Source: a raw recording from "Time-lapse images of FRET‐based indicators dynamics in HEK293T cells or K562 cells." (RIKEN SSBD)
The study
Clustered protocadherins are cell-surface adhesion proteins involved in neuronal self-recognition. The collection tests FRET indicators of their binding between cells, comparing original with optimized linkers and matched with mismatched protocadherin pairs.

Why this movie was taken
It is one of several recordings of the matched γB2-γB2 pair with optimized linkers. Two separately transfected live human HEK293T populations were mixed and imaged 24 h later: one expresses mouse γB2 with the donor mTurquoise2 in EC1, the other γB2 with the acceptor Venus in EC5; both lack the intracellular domain. Top, cyan: donor (405 nm excitation). Bottom, yellow: acceptor excited directly at 515 nm, not a FRET channel. Both panels show the same 27.6 x 7.2 µm field, one confocal plane, 0.046 µm per displayed pixel (raw 0.138). 60 frames, about 1.04 s apart, 0 to 61.2 s. Between frames 10 (9.4 s) and 11 (10.5 s), a brief 515 nm pulse was aimed at an undrawn 2.8 µm circle, centred about 26% from the left and 60% from the top of each panel, to bleach Venus. In this assay, donor brightening there would indicate FRET. Lightly smoothed; fixed contrast per channel; no drift or fading correction; brightest pixels saturate. Temperature unknown.

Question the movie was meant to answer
Does donor intensity at the targeted part of the contact change after the pulse, and how do donor and acceptor there compare with the rest of the contact over time?

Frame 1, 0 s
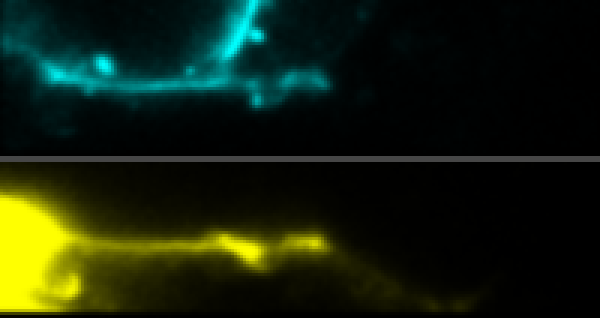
An acceptor HEK293T cell adheres to donor neighbours through a contact built from γB2 protocadherin. From structural work on clustered protocadherins, matching molecules on opposing membranes bind antiparallel through EC1-EC4, with EC1 facing EC4 [PMC5106212]. Binding should therefore bring mTurquoise2 in EC1 of one cell near Venus in EC5 of the other, close enough for excited donor to pass energy to acceptor and emit less. Without their intracellular domain, these proteins report mainly extracellular recognition. Bleaching Venus in a small patch tests this: bound donor there should brighten, while unbleached contact serves as the comparison.

Before the pulse, the contact is already established. One donor cell meets the acceptor cell along a straight line that carries both proteins. A bright donor membrane without matching Venus rises from the end of this line, and beyond it lies a donor-hazed interior with a faint outer edge, so a second, dimmer donor cell probably makes the irregular junction there. Two donor membranes would meet in the rising membrane, so its brightness alone cannot show quenching. Venus is stronger along the contact than along the faint free membrane, which suggests trapping by binding, though folding could contribute, and overlap at this resolution does not prove binding. Donor puncta beside the contact are probably vesicles. The saturated Venus region is unsuitable for comparison. The pulse will target the straight, evenly labelled stretch.

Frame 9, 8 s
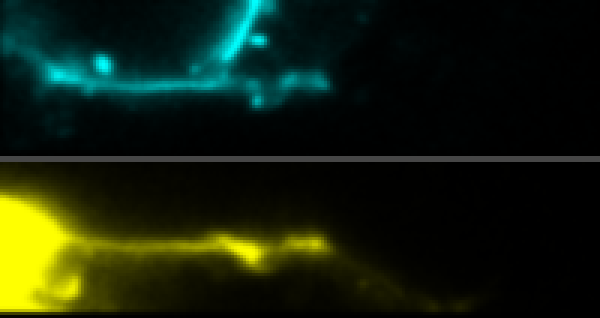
The contact holds steady through the baseline. Over 8 s, the donor and acceptor cells keep the same straight line of apposed membrane and the same irregular junction beyond it, with no sign of peeling apart or spreading. That fits a settled adhesion, although individual γB2 molecules could still bind, release and diffuse without changing this outline.

mTurquoise2 along the straight stretch shows no sustained rise or fall beyond frame-to-frame flicker. Venus dims slightly along the junction and the free membrane, probably because repeated 515 nm imaging slowly bleaches it, though slight focus drift could contribute. A pulse effect should therefore appear as an abrupt, local step in both proteins, judged against unbleached contact.

The donor punctum beside the rising membrane shifts by a fraction of a micrometre, as a vesicle or small membrane protrusion might, while the larger one inside the donor cell barely moves. Neither disturbs the target.

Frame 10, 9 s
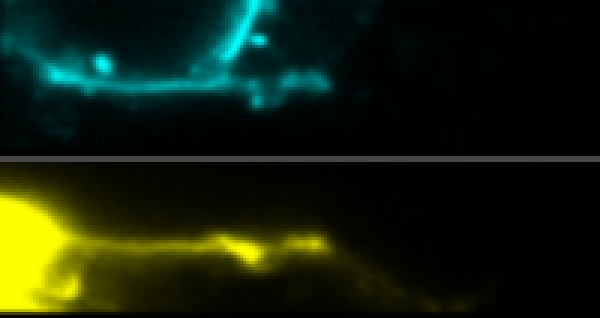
The γB2 contact does not visibly change in this last view before the pulse. The two cells stay apposed along the same straight stretch, where mTurquoise2 and Venus differ from a second earlier by no more than flicker. The small donor puncta and the faint spurs on the acceptor side of the line also keep their places, so no vesicle or protrusion is moving into the target.

The steadiness means that the amount of each protein at the contact is balanced over these seconds, whether the molecules stay bound or exchange quickly. It cannot show how much mTurquoise2 is already quenched by Venus, because a steady donor signal looks the same with many bound pairs or few. Only removing Venus can separate these, and with the line this stable, an abrupt donor rise confined to the target would be hard to attribute to membrane movement.

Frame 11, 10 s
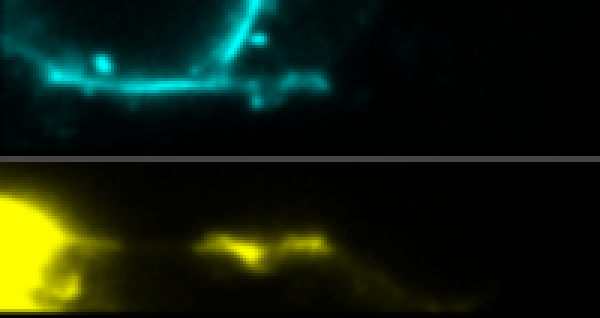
The pulse destroys Venus fluorescence in the acceptor cell's stretch of contact, and mTurquoise2 directly opposite brightens at once, by about half. Venus falls to under a quarter of its earlier level over about 2.8 µm, the width of the target, and to under half over about 3.6 µm. It also drops by roughly 30% in the flanks just outside, probably through light spread or diffusion during the pulse. The donor follows this gradient, rising most where Venus is lost and by about 10% in the partly bleached flank toward the rising membrane. The irregular junction, the rising donor membrane and the puncta stay within flicker.

This is the local step expected if γB2 binding had held donor and acceptor within about 10 nm. The proteins have probably stayed bound: bleached Venus can no longer accept energy, so mTurquoise2 emits it as light. The apposed membrane has not moved, and delivery of new donor would hardly match the bleached patch within a second.

Conversion of bleached Venus into a cyan-emitting form could contribute. So could activation of the donor itself: other cyan proteins brighten 10-15% under yellow-exciting light without any acceptor [PMC3072413], too little to explain this step. A mismatched pair would help test both. Brightening alone does not give the bound fraction.

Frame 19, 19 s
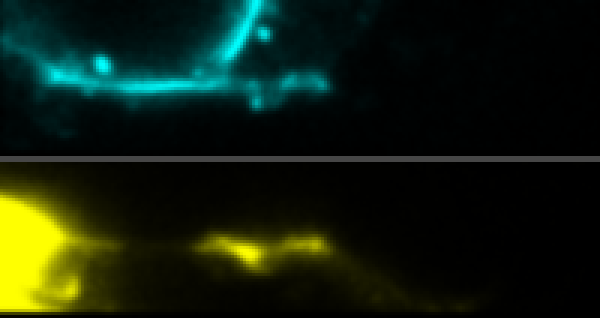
The acceptor cell barely refills the bleached stretch, and mTurquoise2 opposite it stays bright. Nine seconds after the pulse, Venus there remains near background and the gap's edges have not visibly crept inward, while the donor step shows no decay beyond flicker. The two go together: without fluorescent Venus arriving, donor molecules there have no acceptor to quench them, even if they exchange.

Membrane proteins diffusing freely would probably have begun filling a gap this size, so Venus-γB2 is probably held in place by binding across the contact. From structural work, clustered protocadherins also join side by side into lattices, which could slow it further. A sparse supply from the dim free membrane, and fading during imaging, could hide slow recovery. The static edges make light spread likelier than diffusion as the reason the bleached zone exceeded its target.

Meanwhile, the donor punctum beside the rising membrane moves about 0.4 µm away from the contact, so the nearby cell remains active while the adhesion holds.

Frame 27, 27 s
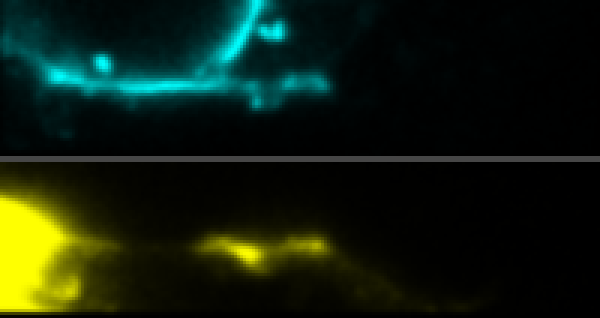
The γB2 adhesion keeps its Venus molecules almost locked in place. About 17 s after the pulse, the bleached stretch is still near background and its edges have not visibly crept inward, while mTurquoise2 opposite stays bright. In other cells, freely diffusing membrane proteins often move at roughly 0.1 µm²/s, enough to spread 2 µm or more in this time, so the longer wait strengthens the case that binding, probably helped by lattice packing, holds γB2 there. The lasting donor rise does not exclude photoconverted Venus, which would be trapped just as firmly.

The clearest change is away from the adhesion. Between 24 and 26 s, a second donor punctum appears about 0.6 µm from the one beside the rising membrane, and by 27 s the two nearly touch. The first does not dim, so another vesicle or membrane protrusion probably entered the focal plane rather than the first splitting. Neither punctum reaches the bleached stretch, so this traffic cannot explain its brighter donor.

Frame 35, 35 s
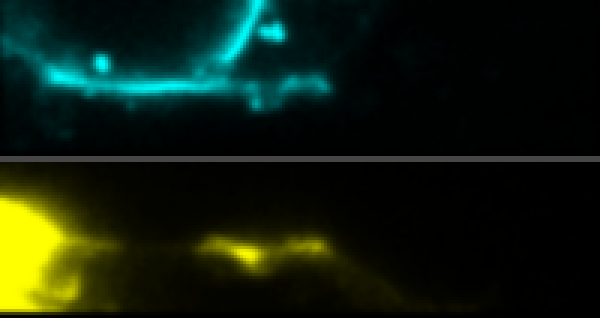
The γB2 adhesion keeps its outline over these 8 s, which extends the evidence that its molecules are held in place. About 25 s after the pulse, the acceptor cell has still not visibly refilled the gap with fluorescent Venus, and mTurquoise2 opposite it remains bright within flicker. Donor relief therefore lasts as long as the acceptor is missing, as expected if the bound pairs persist or any exchange stays among bleached molecules.

Outside the gap, a slower version of the same effect is building. Venus in the far junction has lost about a quarter of its starting signal, probably from continued imaging, and mTurquoise2 there is about 7% above baseline. In the partly bleached flank toward the rising membrane, donor has climbed to nearly 20% above baseline, from about 10% just after the pulse, as Venus kept fading. Gradual acceptor loss would free bound donor in this way, though a slow focus change or donor accumulation could contribute.

The two donor puncta beside the rising membrane stay together for the whole interval, swivelling briefly around 31 to 32 s without separating. They may be vesicles docked to each other or bulges on one protrusion, rather than two bodies passing by chance.

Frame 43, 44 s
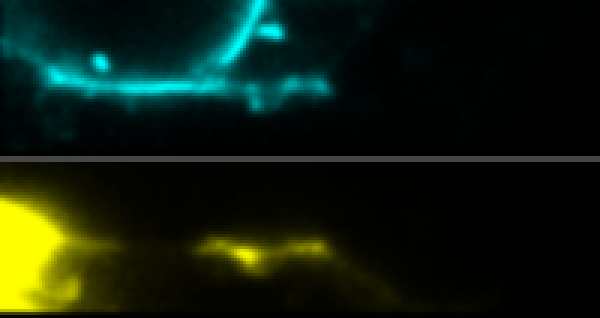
The γB2 adhesion keeps its bleached stretch while donor in the rest of the contact slowly brightens. About 34 s after the pulse, the acceptor cell's gap stays near background, with neither edge creeping in by more than roughly half a micrometre. If diffusion alone governed refilling, that would put effective Venus-γB2 mobility below a few thousandths of a µm²/s, probably tens of times slower than unbound membrane protein. This is only a rough limit, since fading and a dim supply could hide a small mobile fraction.

mTurquoise2 opposite the gap stays bright within flicker, but this does not show that donor molecules are equally fixed. Any donor sliding in from the flanks would also find no working acceptor and brighten, so only the Venus gap reports mobility. In the flank toward the rising membrane, donor is now about 25% above its pre-pulse level, and in the far junction about 10%, while Venus keeps fading in both. That fits bound donor gradually losing its acceptors to imaging light.

The paired donor puncta beside the rising membrane turn slightly between about 40 and 43 s but stay joined, which fits a linked structure.

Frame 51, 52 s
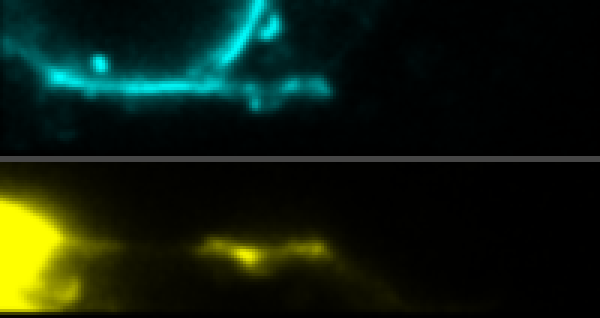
The γB2 adhesion does not visibly change over these 8 s, about 42 s after the pulse. The acceptor cell's bleached stretch remains near background, without filling either from its edges or evenly along its length. The lack of even refilling adds something: yellow proteins of Venus's family can also enter dark states and recover in place without moving. Only about 2% of the original Venus signal came back, within a second of the pulse, and nothing more has followed. Most targeted Venus was therefore probably destroyed rather than temporarily switched off, although continued bleaching by the imaging light could hide a little recovery.

mTurquoise2 opposite stays bright within flicker, consistent with bound donors still lacking a working acceptor. Lasting loss does not exclude photoconverted Venus, since that product could persist too.

The paired donor puncta beside the rising membrane tilt by 47 s and stand steeper by 52 s, still joined. This turning fits linked vesicles or a flexible protrusion and again stays clear of the target.

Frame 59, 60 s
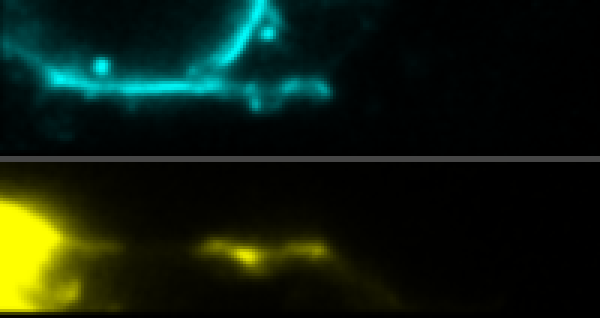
The γB2 adhesion holds to the end of this interval, about 50 s after the pulse. The acceptor cell's bleached stretch has not visibly refilled, and mTurquoise2 opposite stays bright within flicker. Across the movie, donor emission stepped up abruptly once, where and when the pulse removed Venus. Elsewhere in the contact it climbed slowly instead, to nearly 30% above baseline in the flank toward the rising membrane and about 12% in the far junction, as imaging and, in the flank, the pulse removed roughly 40% of Venus. The rising donor membrane, which has little Venus, did not brighten, though its near-saturated signal could hide a small gain. Both fast and slow changes are best explained by γB2 binding between cells having held donor and acceptor within FRET range, with Venus-γB2 largely immobile afterwards. Photoconverted Venus would need a mismatched control to exclude, and the bound fraction is still unknown.

Of the paired donor puncta beside the rising membrane, both are distinct at 56 to 57 s, but by 60 s one is sharp and its partner only a faint streak. The partner probably tilted out of the focal plane; one frame cannot show separation, so the proposed link remains uncertain.

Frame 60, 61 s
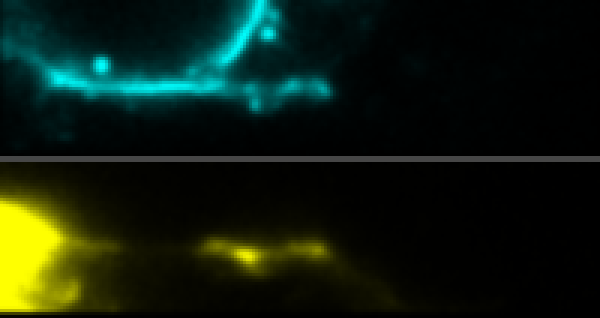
The γB2 adhesion does not visibly change in this last second. About 51 s after the pulse, the acceptor cell's targeted stretch still lacks Venus, and mTurquoise2 opposite it stays bright, with differences from the previous second no larger than flicker. The unbleached junction also keeps both proteins in place, so the cells end the recording still adhering, with the acceptor population across the gap not visibly replaced. The FRET interpretation therefore stands as before, with the same need for a mismatched control.

Beside the rising donor membrane, the sharp punctum holds its place, while the faint streak has drawn into a small spot about 0.8 to 0.9 µm away. That is farther apart than the two lay while both were sharp, about 0.75 µm at most. The partner may be parting from the first, or the spot may be only the in-focus tip of a tilted body, so their link remains unsettled.

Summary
ΓB2 protocadherin joins an acceptor HEK293T cell to a donor cell, and probably to a second, dimmer donor cell beyond the rising membrane, by matched binding. From structural work, EC1 of one molecule faces EC4 of its partner [PMC5106212], so binding should bring mTurquoise2 near enough to Venus to lose energy to it. From 0 to 9 s, the contact was steady, with both proteins along the same straight line and irregular junction. The pulse, between 9.4 and 10.5 s, removed over half of the Venus from about 3.6 µm of the acceptor cell's contact, and most of it within the 2.8 µm target. mTurquoise2 opposite rose by about half in the next frame without the membranes separating, as expected when bound donor loses its acceptor. It stayed bright to 61 s, while the Venus gap barely refilled, so γB2 on the acceptor side was probably held in place by binding and perhaps lattice packing. Outside the gap, Venus faded by roughly 40%, mainly from imaging, and donor there slowly rose, probably the same effect at a slower pace. Elsewhere, donor puncta beside the rising membrane moved and paired by 27 s, and one was faint by 60 s.

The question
Yes, donor intensity at the target rises abruptly by about 50% after the pulse and stays raised to 61 s. The frames on either side of it (9 and 10 s) show the step; those at 27, 52 and 61 s show that it lasts. Venus there falls to about 17% and stays low. The rest of the contact has no matching step: its Venus fades gradually, and its donor climbs slowly, by about 12% in the far junction and nearly 30% in the partly bleached flank toward the rising membrane. The rising donor membrane, with little Venus, does not brighten, though it is near saturation. FRET between bound γB2 molecules best explains this. In two recordings of the same pair with original linkers, the pulse removed a similar share of Venus but donor rose only about 16%, against about 25-55% in three other optimized recordings. Photoconverted Venus or donor activated by the pulse, which reaches 10-15% in other cyan proteins [PMC3072413], is therefore probably a minor part, though no mismatched pair was available to exclude it and protein amounts differ between recordings. Taken at face value, the step implies an apparent FRET efficiency near one third, uncorrected for background, leftover Venus or near-saturated donor pixels; the bound fraction is unknown.

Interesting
1. The acceptor cell does not visibly refill its gap in 51 s. Venus-γB2 may be locked into a lattice; the related γB4 without its intracellular domain forms ordered zigzag arrays between HEK293 cells [PMC11830823]. Low mobility is fairly certain, its cause less so; a dim supply and fading could hide a mobile fraction. Longer recovery recordings could compare contact with free membrane, and wild-type with lattice-breaking γB2 mutants.

2. The irregular junction beyond the rising membrane holds much Venus but modest donor, which brightens slowly as Venus fades. Acceptor excess could quench donor strongly there, a second donor cell could simply express less, or acceptor membrane may fold. I am unsure; bleaching Venus there and imaging membrane dye in three dimensions would help separate these.

3. Donor puncta beside the rising membrane move and pair without matching Venus. They could be vesicles trafficking donor-γB2 or parts of a protrusion. Movement is clear, identity and linkage uncertain. Fast volume imaging with endosome and membrane markers, plus a surface-only label, could distinguish them.

